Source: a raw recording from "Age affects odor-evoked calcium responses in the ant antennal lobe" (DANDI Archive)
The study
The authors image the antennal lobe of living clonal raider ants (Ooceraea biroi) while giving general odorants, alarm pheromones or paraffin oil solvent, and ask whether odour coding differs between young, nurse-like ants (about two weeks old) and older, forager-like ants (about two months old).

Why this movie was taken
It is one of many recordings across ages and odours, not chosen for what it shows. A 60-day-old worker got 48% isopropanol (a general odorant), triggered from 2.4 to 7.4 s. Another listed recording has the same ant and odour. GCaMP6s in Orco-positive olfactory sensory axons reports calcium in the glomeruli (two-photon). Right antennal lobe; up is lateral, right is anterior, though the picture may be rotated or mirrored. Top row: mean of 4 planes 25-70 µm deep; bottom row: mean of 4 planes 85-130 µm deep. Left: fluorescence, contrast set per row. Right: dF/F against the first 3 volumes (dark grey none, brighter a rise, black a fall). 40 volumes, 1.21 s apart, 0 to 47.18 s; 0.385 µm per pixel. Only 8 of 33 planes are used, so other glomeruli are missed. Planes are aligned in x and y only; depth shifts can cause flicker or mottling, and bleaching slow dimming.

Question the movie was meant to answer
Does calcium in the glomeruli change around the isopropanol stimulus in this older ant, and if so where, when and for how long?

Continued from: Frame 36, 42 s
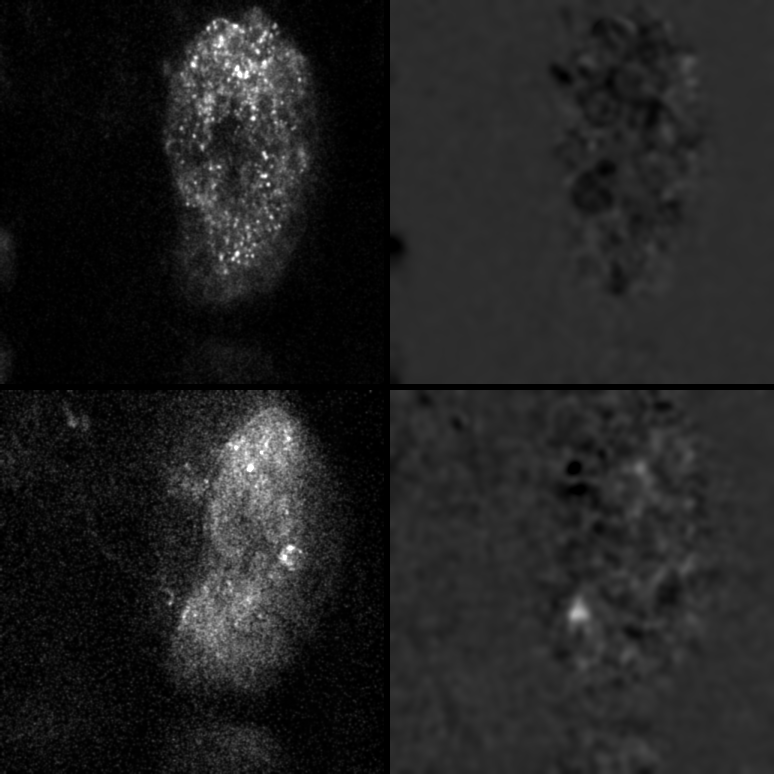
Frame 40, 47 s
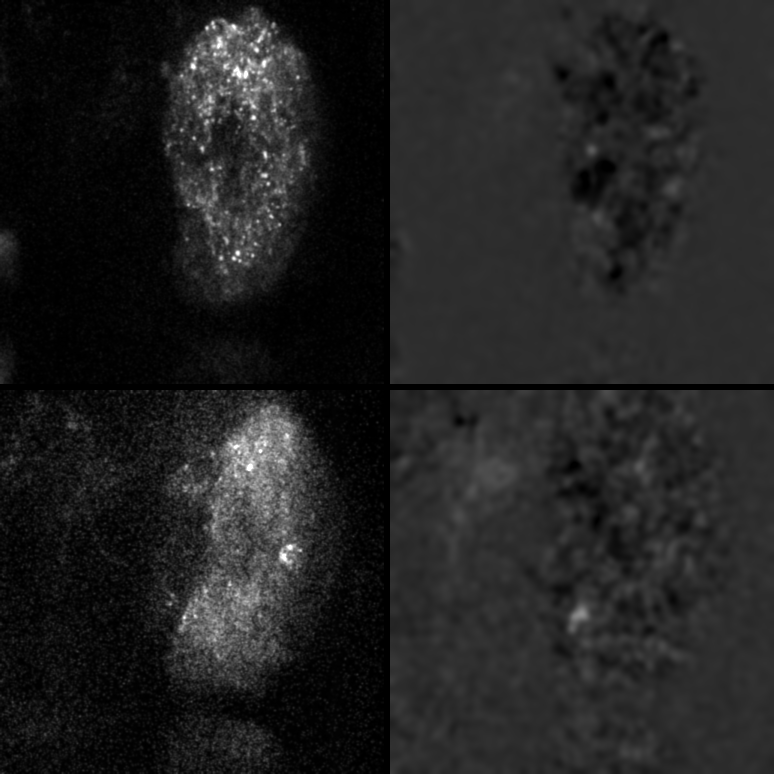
The sensory axons at the medial deep margin keep their GCaMP6s rise almost unchanged through 46 s, then it shrinks and dims at 47 s, nearly 40 s after isopropanol ended. Firing could have slackened, but the loss coincides with signs of another depth shift. In the same volume the tailed structure outside the deep lobe, last bright from about 5 to 19 s, returns faintly without any odour, and the flank fall deepens and becomes ragged. That tips me further toward labelled swellings moving out of the imaged planes, though one volume cannot settle it.

Over the whole recording, the two lateral shallow rises stand out as the probable isopropanol response in these planes. Both began about 2.4 s after the trigger; the outer one peaked near 10 s and both were nearly gone by 24 s. The outer one is the stronger case, because it recurs at the same site and in the same volume in this ant's other isopropanol recording. That site also brightens, a volume later, with propionic acid, so it is not selective for isopropanol, and a movement triggered by the odour puff is not fully excluded. Unsampled glomeruli could also have been recruited.

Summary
Orco-positive sensory neurons carry odour signals from the antenna to antennal-lobe glomeruli. In insects generally, axons sharing a receptor converge there, so an odour should raise calcium in compact patches. At 0 s the labelled neuropil showed no such rise. About 2.4 s after the isopropanol trigger, two GCaMP6s rises appeared at the nominally lateral end of the shallower lobe. The inner one peaked at 6 s and spread outward; the outer one reached about a third above baseline near 10 s, stayed near a quarter until 19 s, and both were nearly gone by 24 s. A nearby flank fall vanished at 13 to 16 s while the outer rise continued, so the two do not share one cause simply. A medial shallow rise began at 15 s and faded to a weak trace by 30 s. A medial deep rise came and went at 15 to 24 s, regrew, held from 33 to 46 s and weakened at 47 s. Repeated depth shifts, clearest at 38 and 47 s, probably explain many of the later changes.

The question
Yes, probably, but in very few places. Calcium rises at two compact sites in the lateral shallow lobe from about 5 s, and lasts at the outer site until about 24 s, some 17 s after the odour ended. Confidence is moderate to high for the outer site: in this ant's other isopropanol recording it rises in the same volume by a similar amount, before that recording's tissue shift, though it decays there by about 20 s. Confidence is lower for the inner site, where the other recording brightens several micrometres away. The outer site also brightens with propionic acid, so it is not isopropanol-selective, and without a solvent trial a movement triggered by the puff cannot be excluded. The sampled deeper neuropil shows no glomerulus-like rise during the odour. The medial rises start too late for a direct response, and unsampled glomeruli could be missed.

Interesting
The outer lateral axons stay bright long after odour offset. Lingering vapour, continued firing or slow calcium clearance could do this; prolonged sensory-axon calcium is known in Drosophila (PMC5960692). Measuring odour concentration at the antenna and adding solvent trials would separate these.

A tailed process outside the deep lobe brightens from about 5 s, peaks at 13 s, fades by 19 s and returns faintly at 47 s. A similar process brightens after odour onset in this ant's other isopropanol recording and with propionic acid. It may be an odour-driven labelled process, or one moved into view when the ant reacts (low confidence in either). Its return at 47 s with a shift favours movement there; a calcium-insensitive red marker would test it.

The medial deep margin holds a compact rise to 46 s. Spontaneous firing in part of a glomerulus could explain it, but bright specks appear at that margin, so swellings drifting into focus are at least as likely. The shallow flank fall is strongest near 8 s and persists from about 18 s; recurring displacement is likelier than inhibition (moderate confidence). Volumetric registration using all 33 planes would test both.

The shallower axons contain many bright puncta, densest toward the lateral end, most of which persist throughout. I am confident they are present, but not what they are: axonal swellings, accumulated indicator or autofluorescent material. Comparing young and old ants, with unlabelled controls and synaptic or lysosomal staining, could show whether age matters.

